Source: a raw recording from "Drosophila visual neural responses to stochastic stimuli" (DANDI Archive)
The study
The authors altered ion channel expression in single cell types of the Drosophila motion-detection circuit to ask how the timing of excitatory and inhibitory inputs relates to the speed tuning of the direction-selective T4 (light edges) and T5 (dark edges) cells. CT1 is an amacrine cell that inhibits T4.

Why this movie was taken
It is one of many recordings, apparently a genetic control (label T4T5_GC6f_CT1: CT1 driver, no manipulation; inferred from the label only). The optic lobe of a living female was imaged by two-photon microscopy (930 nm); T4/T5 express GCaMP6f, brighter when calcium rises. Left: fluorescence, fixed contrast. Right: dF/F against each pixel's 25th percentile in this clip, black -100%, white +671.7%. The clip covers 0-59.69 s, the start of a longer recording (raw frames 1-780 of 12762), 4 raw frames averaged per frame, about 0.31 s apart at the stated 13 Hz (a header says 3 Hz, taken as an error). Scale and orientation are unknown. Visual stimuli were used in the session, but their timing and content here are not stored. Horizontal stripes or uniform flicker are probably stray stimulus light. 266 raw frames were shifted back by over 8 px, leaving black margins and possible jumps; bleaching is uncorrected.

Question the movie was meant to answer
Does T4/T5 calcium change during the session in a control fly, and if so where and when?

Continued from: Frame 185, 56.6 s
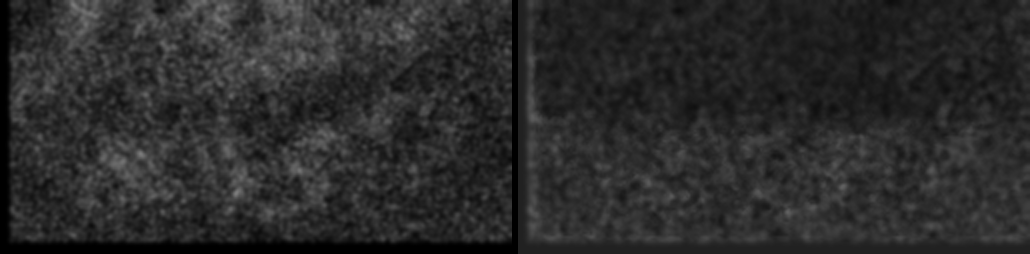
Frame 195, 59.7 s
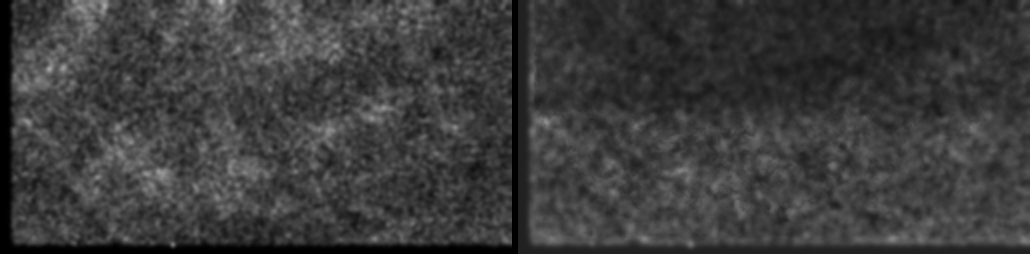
T4/T5 neurites at two separate sites become active one after the other and then quiet, as an edge reaching different columns would produce. A compact neurite at the strip's margin is faint at 57.5 s, clearer by 58.2 s and very bright in fluorescence and dF/F at 58.5–58.8 s. At 58.8 s two adjoining spots mid-field, near rest until then, brighten with dF/F raised mainly at one. They dim at 59.1 s, are still distinct at 59.4 s and leave a weak trace at 59.7 s. Nearby resting patches stay similarly clear, so calcium entry and clearance explain them better than a general focus change. The marginal neurite weakens over the same second, although it lies so close to the coverage edge that small shifts could help reveal or hide it.

The two spots lie on the chain and match its shape at 10.2 s. A faint spot at the same margin also preceded the chain then, near 8.6 s. Background light starts to climb at about 57.5 s, as it did near 9 s, so a repeated brightening of the display probably drives both sites. At 59.7 s the broad increase is mostly this added light, and a patch at one end of the strip is only slightly raised.

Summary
T4 and T5 cells report local edge motion. From other work, each combines a few columns' excitation with differently timed inhibition, partly from CT1, and calcium rises when excitation prevails; their terminals form four direction layers in the lobula plate (PMC7069908). In this apparent control fly, most neurites stayed near baseline while small groups became active and fell silent, often in spatial order. At 10.2–11.1 s activity passed from an oblique chain to an inverted V and the end of the strip, then ran back along a second row until about 14 s. At 33.2–35.7 s it again passed from the chain through the V to the strip's end, and at 45.8–47.7 s it moved the same way, less cleanly. Other groups stayed active for seconds: one from 16 to 24 s with a curved neighbour to about 20 s, a branched group at 27.7–32 s, and the chain from 43 s. One group was active at about 51–52.6 s, and the chain and a marginal neurite at 58.5–59.4 s. Background light rose and fell slowly throughout.

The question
Yes, in small groups of neurites; there is no convincing recruitment of the whole population. Sites were typically bright for under a second within a sweep and for two to eight seconds in the sustained groups. The best evidence is the sweeps at 11.4–13.8 s and 33.2–35.7 s, because successive sites peaked in order while the covered tissue stayed close to its usual place. Blanked frames remove half the field at times, for example at 20.6 and 49.2 s, hiding onsets and lowering the baseline there, so dF/F size in that half is unreliable. Slow background changes add a similar absolute amount to dim and bright tissue, so they are stray light, not calcium. The clip cannot separate T4 from T5, measure tuning, prove which stimulus caused an event, or reveal changes later in the session.

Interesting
First, the stray light probably marks the stimulus. It rose from about 9, 33 and 57.5 s and fell at about 20.6–26 and 46–50 s, and two other control flies showed nearly the same course (correlations 0.97 and 0.92). Both were active near 12–13, 24–25, 33–35 and 46–47 s, close to the sweeps here. Light and dark edges crossing the display are a likely cause. High confidence in the shared light, moderate in the drive: overall activity in this fly does not track the rate of light change, because several groups fire in steady light. Test by aligning all flies to the stimulus log.

Second, the two rows were crossed in opposite directions at 10–14 s, and the chain-to-V order recurred near 34 s. The rows could be different direction layers, or dendrites and terminals with differently oriented maps. High confidence in the order, low in its anatomy. Test by mapping receptive fields and layers with edges in four directions.

Third, some groups stayed bright for seconds while the light was steady, notably the branched group. Repeated excitation, slow calcium clearance or spontaneous activity could explain this. Moderate confidence that it is calcium, because focus may contribute. Test with a calcium-insensitive red marker and recordings in darkness.

